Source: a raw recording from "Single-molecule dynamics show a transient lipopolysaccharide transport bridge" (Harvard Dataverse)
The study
The authors film bacteria (inferred to be live Escherichia coli) with one dye-labelled subunit of the machine, LptA, B, C, D or E, which by general knowledge carries LPS from the inner to the outer membrane. Fast recordings are for tracking spots, slower ones for spot lifetimes.

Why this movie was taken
It is one of a series with arabinose dose labels 0, 1, 5, 15 and 30 (concentrations unknown). Arabinose induces LptC(G153R), a mutant with disrupted binding to LptA; this is dose 30. "43min" in the file name is unexplained. Grey is fluorescently labelled LptC, the inner-membrane-anchored subunit (tag and dye unknown). TIRF lights only the cell side next to the coverslip; cell outlines are not shown. One panel: 150 consecutive frames, 0.10 s apart, 0 to 15.2 s, from the start of a 51 s recording; no stimulus. It is a 30.7 µm crop, 0.080 µm per pixel, smoothed, background-subtracted, with fixed contrast; the brightest objects saturate. Spots can vanish by bleaching, blinking or leaving the lit zone; some may be dye on the glass.

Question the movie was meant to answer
How do labelled LptC spots move when LptC(G153R) is induced at this dose?

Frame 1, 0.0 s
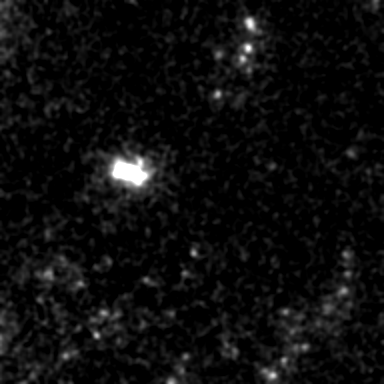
LptC is anchored in the inner membrane by a single helix, with its folded domain in the periplasm. From other work, it joins the LptB2FG transporter, which uses ATP to extract LPS. LptC passes this lipid to LptA, whose jellyroll domains form a bridge to LptD/E in the outer membrane. A bridged LptC should be slowed: when a colicin links the inner-membrane protein TolA to outer-membrane receptors, TolA takes on their low mobility [PMC5852019]. An unbridged one should diffuse more freely, but the contrast need not be sharp, since the inner-membrane protein TonB, which contacts the outer membrane only transiently, was confined to a radius of about 0.27 µm [PMC5147803]. LptC(G153R) binds LptA poorly and is detrimental for growth [PMC4986956]; inducing it could occupy transporters without completing bridges, or displace normal LptC. Either could raise the mobile fraction; the movie tests how the labelled LptC moves at the highest dose.

At this instant labelled LptC appears as sparse, separate spots, probably one or a few molecules each. They gather in loose groups several micrometres long. Sister recordings with outlines show narrow rods packed into small colonies, so each group is probably several neighbouring cells. Fainter haze between spots may be out-of-focus cells or LptC moving fast enough to blur within an exposure. One saturated body, roughly 3 by 2 µm, is probably a heavily labelled or damaged cell, or a dye aggregate, and cannot report single-molecule behaviour. A single frame cannot separate bridged from free LptC.

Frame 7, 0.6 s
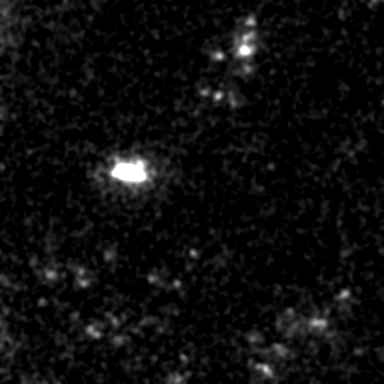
LptC already shows a range of motion: some molecules stay put while other signal redistributes within a few tenths of a second. In the lower-left group, a close pair and a neighbour on each side keep their places from about 0.2 to 0.6 s, within roughly a spot width despite flickering brightness. For comparison, an inner-membrane protein diffusing at around 0.1 µm²/s would typically wander about half a micrometre in 0.6 s. The steady LptC is therefore slowed, perhaps by a bridge, though half a second cannot separate a tether from slow diffusion. A lone spot nearer the centre, apart from any group, moves no more than the localisation error; it behaves like dye stuck to the glass and serves as an immobile reference.

Below that pair, and in the elongated lower-right group, spots rearrange between successive exposures. A diagonal row of distinct spots at 0.2 s has become fewer, more smeared spots by 0.6 s, as expected if unbridged LptC diffuses along the membrane. Crowding, blinking and spots leaving the lit zone could mimic this, so I cannot link individual molecules reliably or attribute the mobility to G153R.

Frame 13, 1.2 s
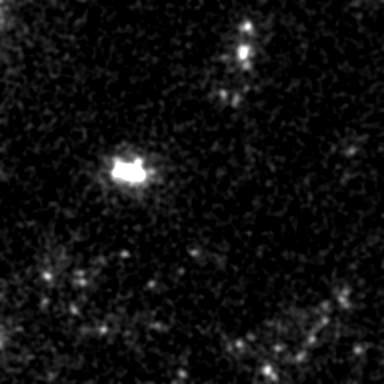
Labelled LptC keeps its mixed behaviour, and slowed molecules are now better supported. The left spot and the neighbouring pair remain within about a spot width (0.3 µm) of their places. The pair dims near 1.0 s yet is seen again at the same sites by 1.2 s, so the dimming looks like blinking or noise rather than departure. One near the lower edge also holds. Such LptC is plausibly still bridged, though confinement within the inner membrane would look similar; the lone central spot, steady to within the localisation error, is more likely dye on the glass.

Below the pair, LptC keeps changing arrangement from one exposure to the next, as expected for unbridged molecules diffusing in the inner membrane. In the lower-right group, smeared signal again resolves into a diagonal row of spots, so the earlier loss of that row was a fluctuation, not a lasting change. Its return along a similar line suggests LptC confined to a membrane strip, but the spots cannot be matched individually. Beside the upper group, one spot fades gradually in place, from bleaching, blinking or leaving the lit zone; that is not evidence of bridge release.

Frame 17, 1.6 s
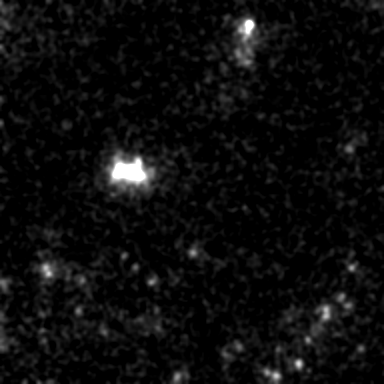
Labelled LptC now offers a mobile molecule that can be followed, if tentatively. In the lower-right group, one spot shifts in small steps by about 0.6 µm over 0.4 s, while the lone central spot stays within a fraction of a spot width. That pace, very roughly 0.2 µm²/s, fits unbridged LptC but lies at the fast end: most spots that can be followed shift only about 0.25 to 0.3 µm in 0.4 s, an apparent 0.05 µm²/s. One short path in a crowded strip cannot give a reliable rate or rule out a swap between neighbours.

The slower LptC population loses signal without moving far. In the lower-left pair, the upper spot disappears by 1.5 s while the lower keeps its place but dims. The left spot also holds as a second lobe appears about half a micrometre away, perhaps LptC arriving or unblinking.

In the upper group, the brightest spot collapses into haze between 1.3 and 1.4 s while the one beyond it brightens. These lie over 2 µm apart, too far for likely membrane diffusion in 0.1 s, so blinking, bleaching or regrouping is likelier than transfer.

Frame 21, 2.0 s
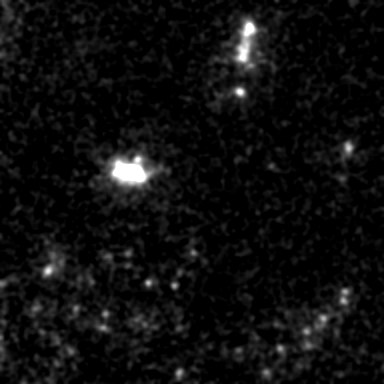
LptC in the upper group gains a molecule that stays put once it is seen. A spot absent at 1.6 s is faint at 1.7 s, bright by 1.8 s, and shifts less than 0.2 µm by 2.0 s. LptC at the fast 0.2 µm²/s would typically move about 0.5 µm in 0.3 s, but the commoner, slower spots would move only about 0.25 µm, so this interval is too short to tell a bridge from slow diffusion. A weak signal within about 0.3 µm at 1.5 s makes unblinking or entry into the lit zone plausible; a fast molecule being captured is also possible. This is not proof of bridge assembly.

Nearby, haze condenses into a bright spot by 1.9 to 2.0 s, so the earlier collapse was not a lasting loss of LptC from that region.

The left and remaining pair spots keep their sites within about a spot width, the last flickering at 1.9 s. The lower-right group still reshuffles along its strip, so faster and slower LptC coexist at this dose.

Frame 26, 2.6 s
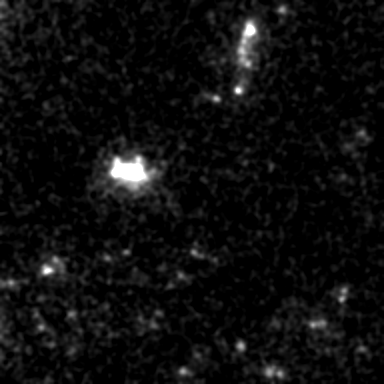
LptC molecules with limited motion lie side by side in what is plausibly one cell. The left spot stays within about 0.1 µm to 2.6 s, and a companion roughly 1 µm away, weak and unsettled at 2.0 s, brightens and stays within about 0.3 µm from 2.1 s. The followed spots typically shift about 0.3 µm in half a second, so the left LptC is clearly slower than most and may be bridged, while the companion cannot be told from slow diffusion.

The recently appeared upper-group LptC keeps its site within about 0.3 µm to 2.6 s, nearly a second, which supports its being slowed, although it splits and dims at 2.3 to 2.4 s. Another LptC between the lower groups brightens and stays put from 2.2 s. If these are bridged, some bridges persist at this dose.

Holding is not permanent in appearance: the remaining pair spot fades, and a spot near the right side stays until 2.3 s, then breaks into faint haze. This could be bridge release followed by diffusion, but bleaching or blinking is equally possible.

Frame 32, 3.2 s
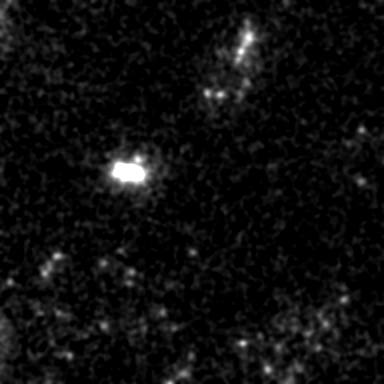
LptC in the left group begins to loosen its steady pattern. The companion beside the left spot stays within about 0.2 µm through 3.2 s, extending a stay that began near 2.1 s; over that second the followed spots would typically cover about 0.45 µm, so it is probably slowed, perhaps through LptA.

The opposite change appears in its neighbour. The left LptC stays compact until 2.9 s, then dims and stretches as though loosening or overlapping a second molecule. In the upper group, both bright spots fade after 2.7 s into a chain of weaker, shifting ones, probably including the LptC followed since 1.8 s. Release, bleaching and blinking all fit.

The LptC between the lower groups keeps its site. A right-side spot re-forms near one place after fading; if it is the one I suggested might have been released, blinking now seems likelier. The lower-right strip still reshuffles, consistent with persistent unbridged LptC.

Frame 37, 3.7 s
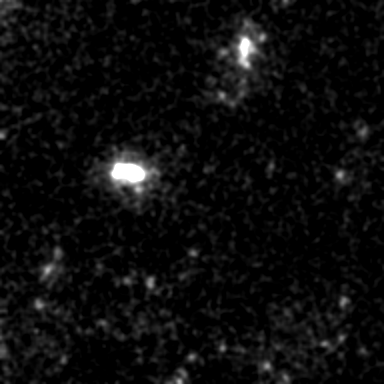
Slowed LptC now appears inside the lower-right group as well, so my picture of that strip as simply reshuffling was incomplete. One LptC near its lower end and another near its upper end each stay within about 0.3 µm from 3.2 to 3.7 s, while weaker signal between them keeps rearranging. That is about what the typical followed spot does in half a second, so a tether is possible but not shown.

In the left group, the two neighbours part in behaviour: the left LptC keeps its site within about 0.3 µm despite smearing at 3.5 s, while its companion shifts roughly 0.4 µm by 3.6 s and is barely visible at 3.7 s. Loosening, exchange with another molecule and bleaching all fit.

In the upper group, LptC signal dims at 3.4 s, then gathers from 3.5 s into a compact, brightening patch. Several molecules may be overlapping or entering the lit zone; this need not be clustering. Below it, a pair holds until 3.4 s, then one member fades while the other remains.

A lower right-side LptC disappears by 3.4 s. The spot seen about 1.7 µm away at 3.7 s is probably a different molecule.

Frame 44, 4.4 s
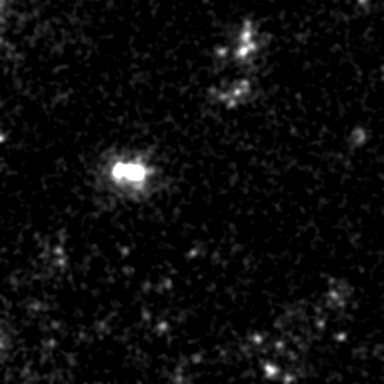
LptC sites turn over unevenly here: some molecules keep their sites while others are lost. In the lower-right group, the upper-end LptC creeps up to about 0.4 µm around 4.0 s and dims at 4.2 s, but stays at its site through 4.4 s, when a second LptC becomes clear about 0.8 µm away. With both present, the newcomer is not the first molecule released; capture or unblinking could explain it. The lower-end LptC drifts roughly 0.6 µm between 3.8 and 4.3 s, dimming on the way, which fits slow diffusion better than a rigid tether. The left LptC loses its compact spot after 3.9 s, leaving shifting signal nearby.

In the upper group, the bright patch stretches by 3.9 s and resolves into several LptC spots by 4.1 s, favouring temporary overlap over lasting clustering. One then stays nearly fixed while weaker signal below it rearranges.

Between the lower groups, another LptC appears by 4.2 s and keeps its place through 4.4 s; capture or unblinking could explain it.

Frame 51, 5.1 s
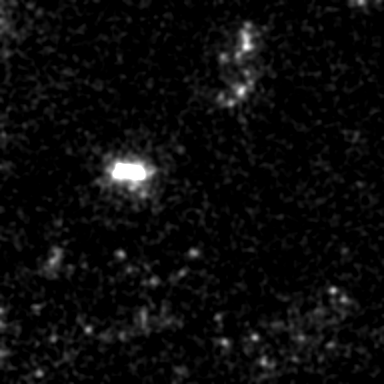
Slowed LptC remains common at this dose, and its losses occur mostly in place. One LptC to the left of the lone reference spot keeps its site within about 0.4 µm. Between the lower groups, a bright LptC holds until 5.0 s, then is gone at 5.1 s with only smeared signal nearby. Bleaching, blinking or escape from a bridge would all look like this. The right-side LptC fades without travelling by 4.7 s, which favours bleaching or leaving the lit zone.

At the lower-right group's upper end, the second LptC sharpens at one site within about 0.3 µm while its older neighbour also stays, so the two are separate molecules and bridge release is not indicated there. The lower-end LptC dims but stays nearby, while between the two ends the arrangement still changes.

The left signal stays within a patch of roughly 1 µm as its shape changes, suggesting overlapping or locally confined LptC rather than one rigid bridge. The upper group keeps rearranging into curved chains, compatible with mobile LptC following the membranes of neighbouring cells.

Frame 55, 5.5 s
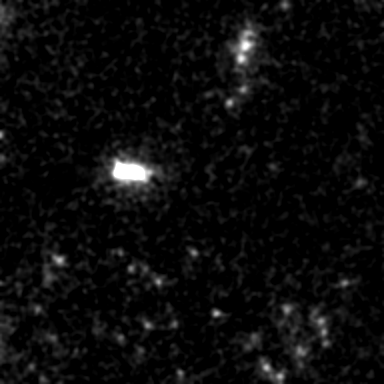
Tethering now shows up in the upper group too, so my picture of its chains as mainly mobile LptC following the membrane was too simple. LptC at the group's lower tip stays within roughly 0.15 µm from 5.1 to 5.5 s, where the commoner, slower spots would typically cover nearly 0.3 µm and faster LptC nearly 0.6 µm. Its neighbour dims at 5.4 s but is seen again within about 0.3 µm, so blinking or noise is likelier than release. Weaker LptC beside them fades, so some of the chain's changing shape probably comes from signal loss rather than travel.

In the lower-right group, the upper-end pair smears at 5.2 s and is lost by 5.3 s, leaving release, bleaching and blinking all open. The lower-end LptC keeps its place and brightens by 5.4 s, with signal between the two ends still rearranging. Another LptC between the lower groups also holds, so slowed, possibly bridged LptC persists alongside apparently mobile LptC.

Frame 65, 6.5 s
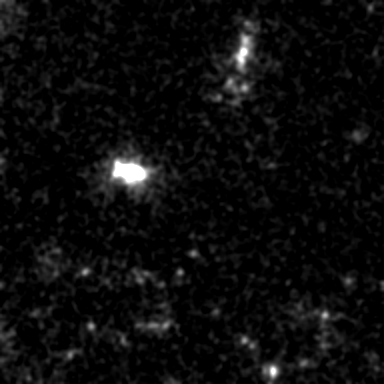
Several LptC molecules keep a recognisable arrangement here despite changing brightness. To the right of the left LptC, a row of four spots about 4 µm long persists from 5.5 to 6.2 s, the inner and end sites wandering by roughly 0.3 to 0.5 µm. The row bends across differently angled strips of signal, so it probably spans neighbouring cells rather than one. Wandering of that size is usual for the followed spots, so slow or confined LptC explains it without requiring bridges. The row weakens at 6.3 s while the lone reference spot stays visible, so a field-wide focus change is unlikely.

The left LptC holds until 6.2 s, then dissolves into haze. A new spot appears about 2.3 µm away by 6.0 s, while the left one is still present, so it is not the same molecule released; it stays put through 6.5 s.

The upper group's tip LptC keeps its site within about 0.2 µm to 6.2 s, over a second in all and the best case yet for a tether, then weakens and smears from 6.3 s; release or bleaching fits. In the lower-right group, one spot drifts roughly 0.6 µm from 5.7 to 6.3 s, about what LptC at 0.2 µm²/s would cover.

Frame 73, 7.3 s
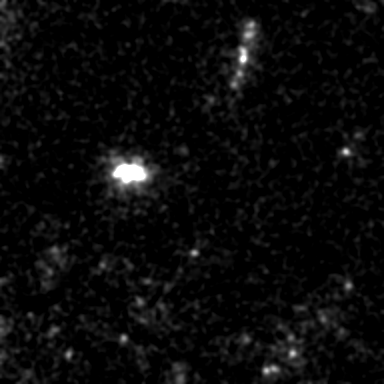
Labelled LptC begins new stationary episodes at this dose as others end. At the right side, one LptC becomes clear from 6.8 s, stays within about 0.2 µm through 7.3 s and brightens, where the followed spots typically cover about 0.3 µm and faster LptC 0.6 µm. A newly assembled bridge or an unblinking dye could both give this.

In the left and central area, the recently appeared LptC is lost by 6.8 s. A spot then seen nearly 2 µm away is probably another molecule, and keeps its place within about 0.4 µm until 7.3 s. One in the row beside it shifts roughly 0.6 µm by 7.0 s, then slows, as if captured, although spots overlap there.

In the upper group, the brightest LptC blurs into a streak at 7.2 s yet is seen again at its site, favouring blinking or noise over release. The surrounding signal now lies along a line about 5 µm long, as expected for LptC along one rod-shaped cell or two lying end to end. The lowest lower-right site also holds.

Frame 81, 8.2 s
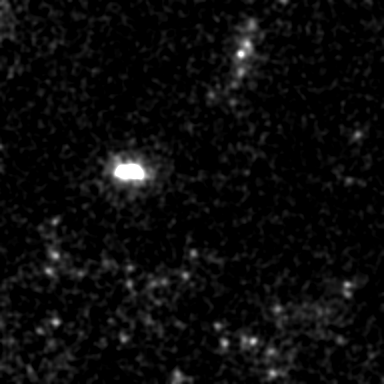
LptC in the left group resolves from haze into a pair with limited motion. One LptC sharpens by 7.4 s; its partner, about 1.5 µm away, is faint from the start of this interval and clearer by 7.7 s. Both stay within about 0.3 µm to 8.2 s, whereas LptC at 0.2 µm²/s would typically cover 0.6 to 0.8 µm and the commoner, slower spots 0.3 to 0.4 µm. They are not fast molecules and may be bridged, but slow diffusion is not excluded. To their right, another LptC keeps its site within about 0.4 µm before fading, while one between them dissolves into haze at 7.8 s, so release or bleaching could explain that loss.

The right-side LptC dims and becomes two weak lobes at 7.7 s, is bright again at 7.9 s about half a micrometre away, and is lost by 8.1 s; loosening or a second molecule would both fit. A neighbour nearly 2 µm away has been visible since about 7.3 s and still holds, so it is a different molecule. In the lower-right group, one site lasts to 7.9 s, then vanishes. Meanwhile the upper group's bright site dims and resolves into two spots, suggesting overlapping molecules. Stationary episodes thus persist at this dose, with limited duration.

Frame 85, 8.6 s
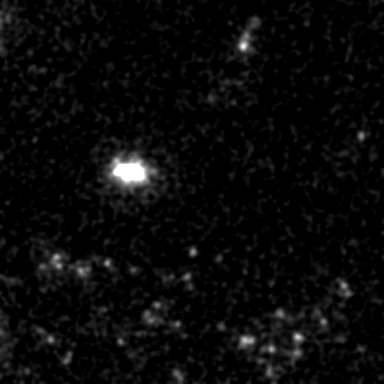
LptC with limited motion extends along the left group, where weak neighbours are about as steady as the pair. Two faint LptC spots to its right stay within about 0.2 µm from 8.3 to 8.5 s; by 8.6 s the farther one brightens in place while the nearer one begins to split. Bridging to LptA could explain the steadiness, but the followed spots typically move only about 0.2 µm in that time, so slow diffusion fits as well. Of the pair, the upper LptC keeps its site, while the lower dims and creeps about 0.5 µm before fading by 8.6 s.

Farther along, two LptC spots that began about 1.2 µm apart close to 0.9 µm by 8.4 s, then smear into haze, compatible with unbridged diffusion, though blinking could mimic it.

The upper group spreads into weak signal by 8.4 s, then one bright spot forms near its former pair while the lower chain is lost; regrouping or unblinking fits better than a bridge-assembly claim. Several lower-right LptC sites hold.

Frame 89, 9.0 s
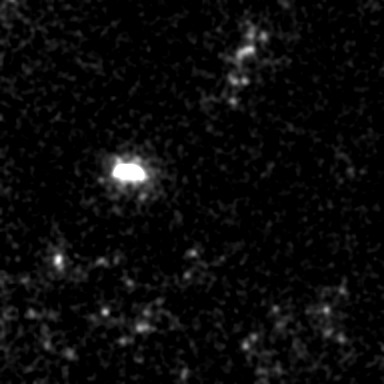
Held LptC in the left group now shows both gain and loss of signal without travel. The left LptC keeps two overlapping lobes within about 0.3 µm until 8.9 s, then sharpens into one bright spot at 9.0 s; one dye brightening, or another LptC joining the site, could explain this. The lower pair member I suspected of creeping fades near its place by 9.0 s. The neighbour to its right stays within about 0.1 µm to 8.8 s, then dims and shifts roughly 0.4 µm, compatible with loosening. Below, an LptC seen at 8.7 s disappears at 8.8 s and returns within 0.2 µm, so blinking is likely.

The upper group's lower chain was not lastingly lost: signal returns from 8.8 s, with one LptC fixed within 0.1 µm, while the bright spot above spreads into several. The right-side LptC holds to 8.8 s, then vanishes. The lone central LptC and a lower-right pair persist.

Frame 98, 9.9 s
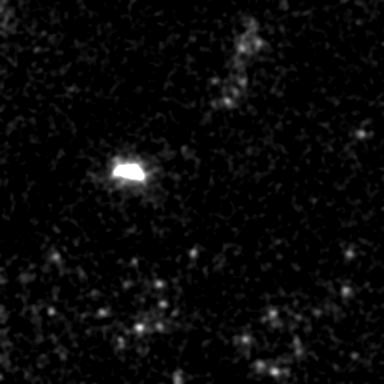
LptC signal in the left group thins, leaving one long-lived slow molecule prominent. The number of visible left-group spots falls by roughly half after 9.0 s, probably from bleaching, blinking or leaving the lit zone. The bright left LptC keeps its site within about 0.25 µm to 9.8 s, then dims and shifts roughly 0.3 µm. LptC at 0.2 µm²/s would typically cover 0.8 µm in that time and the commoner, slower spots 0.4 µm, so it was probably held, though bleaching or release could explain its weakening. To its right, a fainter LptC stays within about 0.3 µm despite nearly vanishing at 9.8 s.

Farther along, a smeared patch sharpens at 9.6 s into an LptC that then moves less than 0.1 µm, with a similarly steady neighbour. The patch probably included these molecules, perhaps with mobile LptC passing around them.

On the right side, stationary LptC recurs at two sites. A third spot, visible from 9.1 to 9.2 s, lies within about 0.3 µm of the right-side LptC that vanished at 8.9 s, so it is probably the same dye unblinking or another LptC in that cell, not dye on bare glass. The upper group's bright signal fades into haze, while its lower-tip LptC creeps only 0.3 to 0.5 µm.

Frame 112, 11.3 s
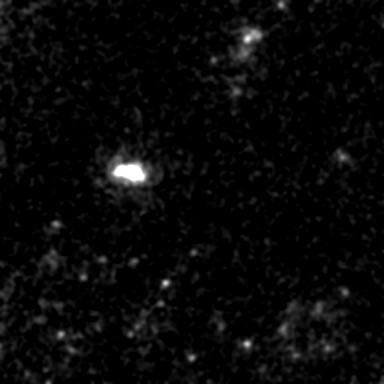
LptC signal fades and returns at some sites, while the lower-right group thins. Between the left and central areas, the lower of two right-hand neighbours dims to about half or less from 10.2 s, flickers weakly at its site, and strengthens again by 11.1 s, all within about 0.3 µm; blinking or another LptC at that place fits better than departure. Its upper partner returns roughly 0.6 µm away, so exchange or limited diffusion is possible there. A weak pair farther left keeps its spacing from 10.4 to 11.1 s.

In the lower-right group, one LptC stays within about 0.5 µm throughout, close to what the slower, commoner spots would cover. An adjacent pair holds to 10.6 s, then disappears, and by 11.0 s fewer LptC spots remain in the group, probably from bleaching or leaving the lit zone.

Other LptC spreads: a bright central spot gives way by 10.6 s to a streak about 2 µm long, compatible with unbridged LptC moving along a cell, or overlapping molecules. The right-side LptC creeps about 0.5 µm before fading by 10.9 s, so it is a membrane molecule rather than dye on glass; another appears from 10.7 s, over 2 µm along the same strip. The lone central spot, by contrast, still does not move.

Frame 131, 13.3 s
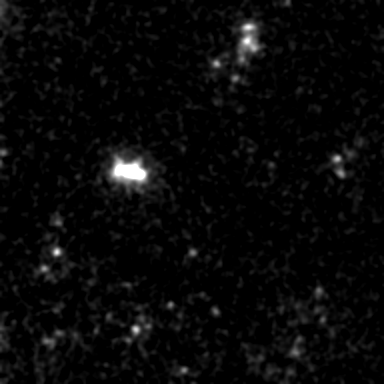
LptC again settles out of haze in the left group. One LptC is present from about 11.5 s and a partner about 1.5 µm away from about 12.0 s; both flicker but remain within roughly 0.4 µm to 13.3 s, the upper becoming two-lobed at 13.0 s as if a second molecule overlaps it. Over a second or more that is less than the 0.45 to 0.5 µm of the slower spots and far below LptC at 0.2 µm²/s, so tethering or confinement is plausible. Lower down, another LptC smears at 13.0 s but is seen again within 0.2 µm, favouring blinking or mobile LptC passing by over release.

Of the two neighbours right of the pair, one holds near its site to 12.5 s, then moves roughly 0.6 µm by 13.1 s, about what LptC at 0.2 µm²/s would cover; release into free diffusion is possible, as is exchange. Both are then lost.

The newer right-side LptC holds to 12.2 s and weakens; by 13.3 s two spots lie there with fainter signal beside them, in keeping with a sparsely labelled cell. The lower-right group, already thinned near 11 s, stays at about half its former number of spots, plausibly by bleaching, while the upper group stays bright.

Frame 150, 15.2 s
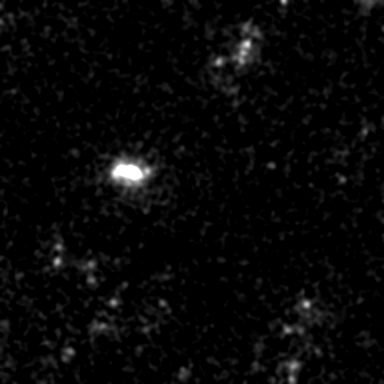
Labelled LptC still shows slow and faster molecules as the stretch ends, with less signal than at the start. The lone central spot, steady to within the localisation error since the beginning, drops to background in a single step just after 13.3 s and does not return by 15.2 s. Single-step loss from a constant level, apart from any cell group, is what one bleaching dye on the glass would do, so it says nothing about bridge lifetime.

Elsewhere an LptC right of the left pair stays within about 0.3 µm from 13.9 to 14.9 s, where the slower spots would typically cover about 0.45 µm; a tether is possible. The left pair itself breaks into a shifting chain by 13.9 s. On the right side, the lower LptC stays within about 0.4 µm to 14.6 s and then dims, drifting about half a micrometre by 15.2 s. The upper seems to jump about 1.1 µm by 13.9 s, but a faint spot already sat near the new site from 12.9 s, so a neighbour brightening is likelier than diffusion followed by capture.

The lower-right group regains some bright spots from 13.6 s but only part of its earlier number, so bleaching probably accounts for much of its thinning. Faster and slower LptC thus coexist at this dose, but attributing their balance to G153R requires the other doses.

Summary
From other work, LptC sits in the inner membrane with LptB2FG and passes LPS to LptA, whose bridge reaches LptD/E in the outer membrane. Coupling to the outer membrane slows an inner-membrane protein [PMC5852019], so bridged LptC should move less than unbridged LptC. Here labelled LptC shows a broad, continuous range of mobility rather than two clean classes. Followed spots shift a median of about 0.25 to 0.3 µm in 0.4 s, an apparent 0.05 µm²/s; a few stay within 0.15 to 0.2 µm for a second (the upper-group tip, 5.1 to 6.2 s), and a few reach about 0.2 µm²/s (lower-right strip, 1.1 to 1.5 s). The only spot fixed to within the localisation error, the lone central one, lies apart from the cells and vanishes in one step just after 13.3 s, so it is probably dye on glass. Most other spots fade near where they were last seen, which favours bleaching or blinking over visible release, though fast release could look similar. Visible spots fall by roughly a third over 15 s, as they also do without arabinose, so bleaching is the main trend; the mobility of the remaining spots does not change.

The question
With LptC(G153R) induced at this dose, most visible labelled LptC moves slowly, around 0.05 µm²/s, between nearly fixed and about 0.2 µm²/s. The movie answers only partly. The same measurement gives about 0.05 to 0.06 µm²/s in three other recordings at this dose and about 0.06 in two without arabinose, so the visible spots show no sign that G153R sets LptC loose. This is not proof of no effect: fast molecules blur into haze or break the track, so the visible set favours slow ones, and few fields were compared. Slow also does not prove bridged, since the inner-membrane protein TonB was confined to a radius of about 0.27 µm [PMC5147803]. Faster exposures or lifetimes across all doses are needed.

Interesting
First, long-followed LptC spreads less than free diffusion would predict: its squared displacement grows only about twofold between 0.5 and 2 s. Confinement, by a bridge, by LptB2FG or by local membrane barriers, is possible, although losing fast molecules from the tracks would bias the result the same way. Confidence is low to moderate; co-tracking LptB and LptD would test it.

Second, LptC signal returned within about 0.3 µm of lost sites (1.2, 9.1, 11.1 s). Over the next second such a site is re-lit in about 18% of frames, against 10 to 13% several seconds later, so crowding explains much of it and blinking or recapture at long-lived LptA–LptD/E sites only the excess. Confidence is low; blinking in fixed cells and two-colour imaging with LptD would separate these.

Third, groups differed in brightness and crowding more than in mobility: the upper group stayed bright, while the lower-right group lost about half its spots near 11 s and recovered only partly. Each group is probably several rods, which may differ in label, focus or G153R level, since arabinose induction can be uneven between cells. Confidence is low; cell outlines and a reporter of G153R expression would allow tracking by cell.

